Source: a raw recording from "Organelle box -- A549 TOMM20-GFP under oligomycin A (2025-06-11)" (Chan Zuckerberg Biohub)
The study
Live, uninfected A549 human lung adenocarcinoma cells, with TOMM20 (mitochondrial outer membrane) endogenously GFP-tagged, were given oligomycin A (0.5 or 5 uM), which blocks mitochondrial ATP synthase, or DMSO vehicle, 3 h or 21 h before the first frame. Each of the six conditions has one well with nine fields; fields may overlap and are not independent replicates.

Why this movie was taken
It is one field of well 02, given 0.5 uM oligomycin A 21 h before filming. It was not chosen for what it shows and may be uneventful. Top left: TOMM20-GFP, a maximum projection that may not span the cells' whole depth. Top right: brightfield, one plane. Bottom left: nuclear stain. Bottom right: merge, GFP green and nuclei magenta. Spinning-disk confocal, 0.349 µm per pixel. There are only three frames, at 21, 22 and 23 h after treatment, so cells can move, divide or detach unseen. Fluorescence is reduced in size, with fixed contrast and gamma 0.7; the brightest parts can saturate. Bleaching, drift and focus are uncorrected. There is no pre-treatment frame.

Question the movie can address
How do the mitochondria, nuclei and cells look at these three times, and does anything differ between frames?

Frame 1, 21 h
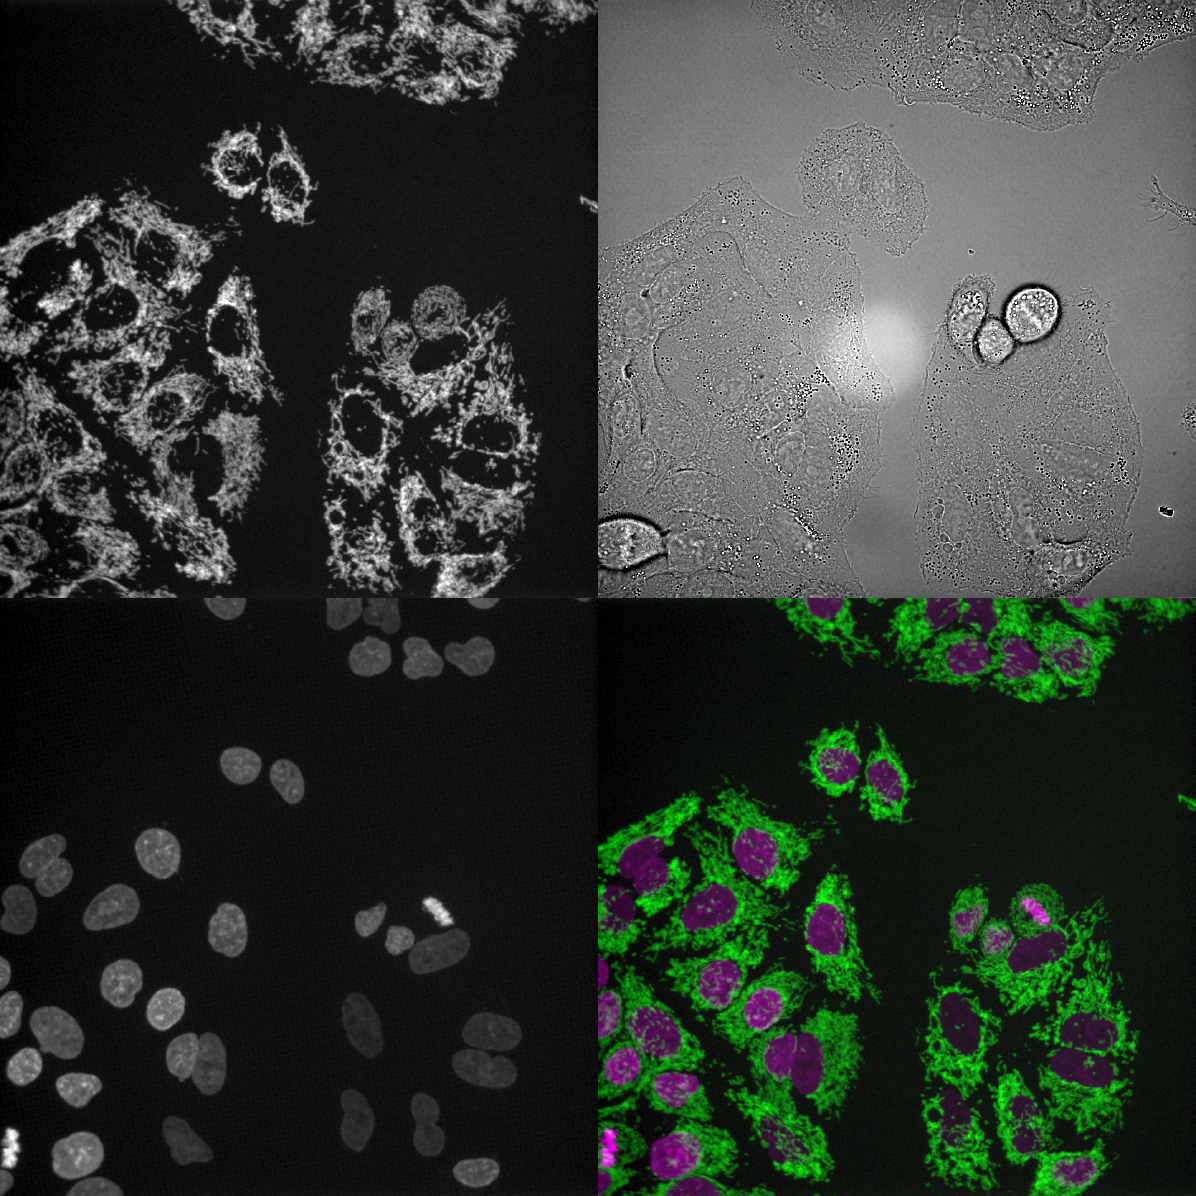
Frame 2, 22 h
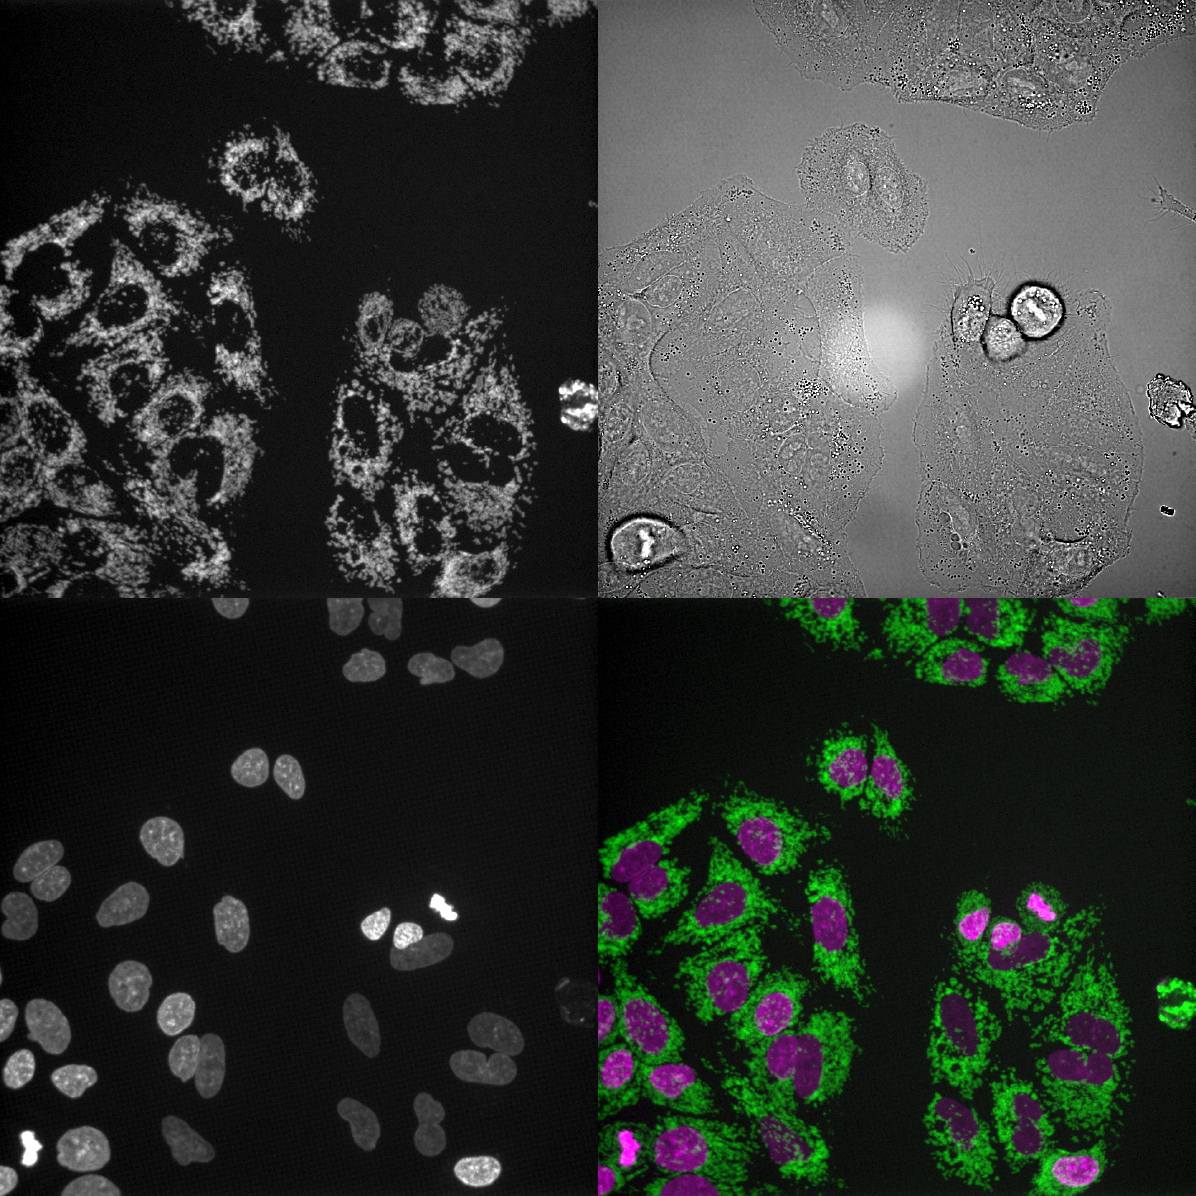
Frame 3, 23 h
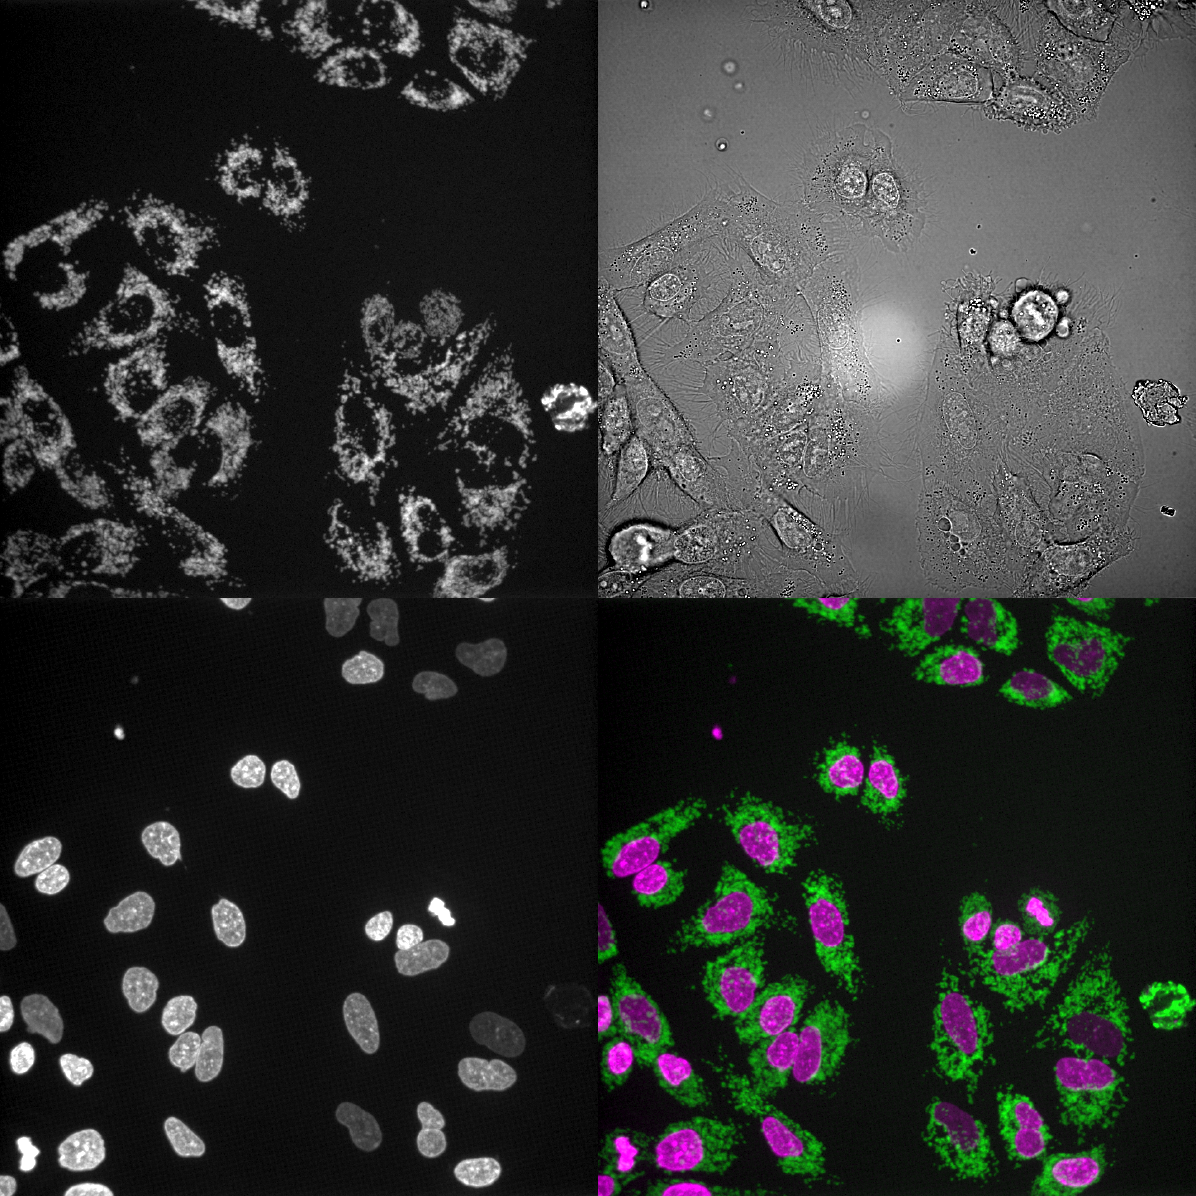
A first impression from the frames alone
Near-synchronous loss of mitochondrial tubules after 21 h of apparent tolerance. Seen: dense tubular mats at 21 h become mostly short rods and dots by 22 h in nearly every cell, before the broad retraction seen at 23 h. Inference: after 21 h of constant drug, the timing points to a trigger that starts with filming (light, dye, or incubation change), possibly acting on cells with no energetic reserve. The notes record that vehicle fields also lose tubules, in one case less, so sensitisation is plausible but unproven.

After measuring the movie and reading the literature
Mitochondria break up as imaging proceeds
In one field of cells kept 21 hours in a drug that blocks mitochondrial ATP production, thread-like mitochondria broke into short pieces between two pictures an hour apart; the same change, at the same frame, in cells treated for only 3 hours, and less evenly in two fields without drug, points to the imaging session and not to the length of treatment, but no unfilmed control exists.

The control that would decide the cause, a field first imaged at 22 or 23 h, or one kept dark or without dye, does not exist in the movies available. What follows is therefore about timing, not mechanism.

In the main field, cells that had spent 21 h in oligomycin still had long, looped mitochondria at the first frame. An hour later most flat cells held short rods and dots. A long-line measure fell in about 29 of 33 matched cells, and all four hidden tiles of frame 2 were scored as dots. Cells drew back further by frame 3.

Focus and bleaching do not explain it. Two measures that blur raises, line-opening and branch-segment length, both fell. Skeleton length fell too, but blur lowers it, so it counts for less. A projection of limited depth could cut tubules in thickening cells; I could not test that, though separated rods also appear at thin edges.

All four oligomycin movies opened start tubular and change by their second frame, three after 21 h of drug and one after 3 h. The change keeps time with the frame number. Both vehicle movies move the same way, clearly at 3 h and weakly at 21 h, and both lose covered area. A delayed direct drug effect is very unlikely; a session-wide stress is the best reading. Light, dye, medium, temperature and gas all remain possible, and the record's four imaging rounds from about 20 h mean that frame 1 may not be the first exposure.

Whether oligomycin sensitises cells is open. Skeleton and segment length fall more in four of four drug movies than in two of two vehicle movies. But blobness rises equally in all six, and by line-opening and hidden scores the 3 h vehicle well falls as much as drug. A per-cell line measure found no majority fall in the other movies. Each condition is one well. I put sensitisation at about 45%; 'no energetic reserve' is untested.

Nuclear stain rises 1.9-2.3-fold in the drug movies and 1.0- and 1.7-fold in vehicle, mostly after the tubules are lost, so it is more likely a parallel or later sign (inference).

The nearest paper opened, PMC11853634, shows excitation light reshaping mitochondria; PMC10247858 shows oligomycin fragmenting them. What is left is the shared timing at 3 h and 21 h of drug in one dataset. Its practical use is a caution: in these six movies later frames may mix drug response with session stress, so the first frame is the safer comparison.

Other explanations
1. Delayed direct drug effect at 21-22 h: under 5%. The 3 h oligomycin well changes between the same frames, and vehicle moves too.
2. Image artefact. Defocus, dimming or bleaching as sole cause: under 5%, because simulated blur and dimming raise line-opening and segment length, while both fall. Maximum projection of a limited depth: about 10% as a large contributor; a thickening cell could lose part of a tubule from the projected slab. I could not test this without the z-stack. Against it, thin cell edges also show separated rods and area falls only 6% by frame 2. Size reduction, gamma and video compression are the same in every frame.
3. Environment rather than light: about 30%. Fits everything seen.
4. Extra nuclear dye boosting light damage under oligomycin: about 20% as contributor. Median nuclear signal rises 1.9-2.3-fold by frame 3 in 4 of 4 oligomycin movies against 1.0- and 1.7-fold in DMSO, but most of the rise comes after the tubule loss, DMSO 3 h is close to the drug range, and segmented nuclei differ between frames.
5. Well, density or starting-shape differences mimic sensitisation: about 40%. One well per condition.

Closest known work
NEAREST: PMC11853634 (opened, selected passages). Fluorescence excitation reshapes mitochondria and the result depends on the microscope type. Same: imaging alters mitochondrial shape. Differs: pearl-necklace form, fibroblasts with reduced fission, red dyes, light dose tested; here GFP tag, A549, fragments, light not tested.
PMC10247858 (opened, selected passages): oligomycin and other complex V inhibitors fragment mitochondria and cleave OPA1 in HepG2. Differs: attributed to drug; here cells under drug for 21 h still look tubular at the first frame.
PMC8161535 (opened, selected passages): illumination swells and rounds mitochondria in super-resolution imaging.
PMC12738901 (opened, selected passages): light-dose stress framework; warns that temperature and media can mimic it.
PMC11468280 (opened, selected passages): Hoechst and light toxicity, not mitochondrial shape.
PMC11451547 (abstract only): AMPK-MFF-DRP1 fragmentation under bioenergetic stress.
LEFT AS NEW: only the coincidence of timing at 3 h and 21 h of oligomycin; sensitisation would be new but is not shown. Searches 25, 27 and 37 returned no paper on it.

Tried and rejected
Correction to my earlier version: I had set aside segment length and blobness as insensitive. Both do register the frame 1 to 2 change in 6 of 6 movies; segment length supports a drug difference and blobness does not, and both are now reported. Truly inconclusive: long-line response and isolated-object length and component size, reported above because they went against the reading. Per-cell dye correlations in a check (rho -0.56 to +0.20, frames 1 to 2) rest on the weak line measure and are not used. Hidden scoring was done by me after seeing the movies, with only four, sometimes overlapping, tiles per frame; its p values are not inferential. A check failed on a library argument. Saturation is at most 0.0011; no repeated frame or large drift is seen.

